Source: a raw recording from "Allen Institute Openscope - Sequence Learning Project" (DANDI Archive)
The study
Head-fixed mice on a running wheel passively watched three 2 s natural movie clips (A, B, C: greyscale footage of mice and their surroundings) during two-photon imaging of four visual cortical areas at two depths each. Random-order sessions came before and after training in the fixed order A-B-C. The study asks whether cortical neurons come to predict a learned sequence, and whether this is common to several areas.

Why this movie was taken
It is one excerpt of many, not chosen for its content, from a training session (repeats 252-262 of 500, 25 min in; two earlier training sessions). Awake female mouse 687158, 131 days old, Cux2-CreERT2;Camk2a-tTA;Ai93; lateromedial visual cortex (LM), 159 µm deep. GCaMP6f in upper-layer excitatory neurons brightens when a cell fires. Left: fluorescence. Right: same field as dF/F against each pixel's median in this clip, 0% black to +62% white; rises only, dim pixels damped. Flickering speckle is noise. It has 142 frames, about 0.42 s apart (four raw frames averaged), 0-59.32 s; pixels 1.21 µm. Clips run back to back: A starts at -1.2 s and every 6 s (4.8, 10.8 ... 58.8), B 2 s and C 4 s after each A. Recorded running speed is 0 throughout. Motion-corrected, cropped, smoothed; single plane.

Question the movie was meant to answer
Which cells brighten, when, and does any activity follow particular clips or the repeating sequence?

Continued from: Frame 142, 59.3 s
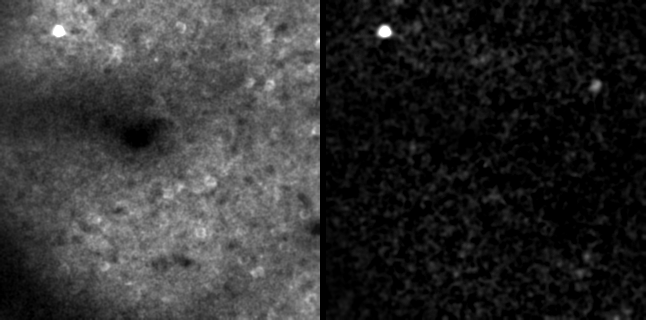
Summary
LM's layer 2/3 pyramidal neurons code this footage sparsely. Small sets of cells fire brief bursts, calcium enters, and GCaMP6f brightens and fades within about a second, while most of the population stays quiet. Three moments in the 6 s cycle recruit the same cells. During clip A, a lower-left neuron is active in all ten repeats and its neighbour, usually just after it, clearly in nine. Around B-to-C, a soma just right of centre fires in all ten cycles (2.5-56.8 s), usually with the ring-shaped soma left of the lower vessel shadow and often a lower-right cell; upper-left and upper-right neurons follow in most cycles. Around C-to-A, a top-edge neuron fires in all ten, with variable strength.

Between these episodes, for instance at 24.8-26.1 and 58.5 s, the field is nearly silent. At 8.0, 34.1 and 39.1 s the whole plane glows 3-7% above its usual level without measurable movement, probably shared calcium in dendrites and axons.

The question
Yes: particular neurons brighten at repeatable times in the cycle. The central soma is clearest. Its rises at 2.5, 8.4, 26.5 and 50.5 s come too early for C's onset to cause them. It is not perfectly selective, firing also at 4.6 and 6.7 s. The top-edge cell rises so close to A's restart that late-C content, A's onset and anticipation stay open. No early-B cell repeats as dependably.

This movie alone cannot separate late-B content from anticipation of C. A random-order recording of the same mouse five days earlier, before any training, can help, because several of these cells can be matched by position. There the central, ring-shaped and lower-right cells respond around the end of all seven B clips, whether B, C or a grey screen follows, and not at the start of C after other stimuli. Late-B content therefore explains them without learned prediction. Training might still have changed their strength; that recording's plane is nominally 17 µm deeper, so amplitudes cannot be compared safely.

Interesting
Activity passes between cells in order. The central pair precedes the upper neurons (14.7-15.1, 32.8-33.2, 38.7-39.1, 56.8-57.2 s), and one lower-left cell usually precedes its neighbour (17.7-18.1, 23.6-24.4, 47.5-48.4 s). In the random-order recording the upper-right cell followed C's start after grey, A or B, so this handover probably joins late-B cells to early-C cells rather than being a chain of connections. Playing clips reversed or as isolated frames, then photostimulating the leading cell, would test this.

Partners join unevenly: the first three cells saturate together at 14.7 and 32.8 s, but the central one dominates at 44.6 and 50.9 s. Shared arousal or fluctuating input could set recruitment. Small bursts can also be missed: in field-wide GCaMP6f imaging, often under 10% of single spikes are detected (PMC8060029). Correlating all repeats with pupil size and facial movement would help.

Dendrites light up around strongly active somata (2.5, 38.7 s; upper-right cell at 33.2 s). Back-propagating spikes probably open calcium channels there, though local dendritic events could contribute. Confidence is moderate for calcium in the dendrites and low for its mechanism. Faster, multi-plane dendritic imaging could test whether the dendrites or the soma lead.

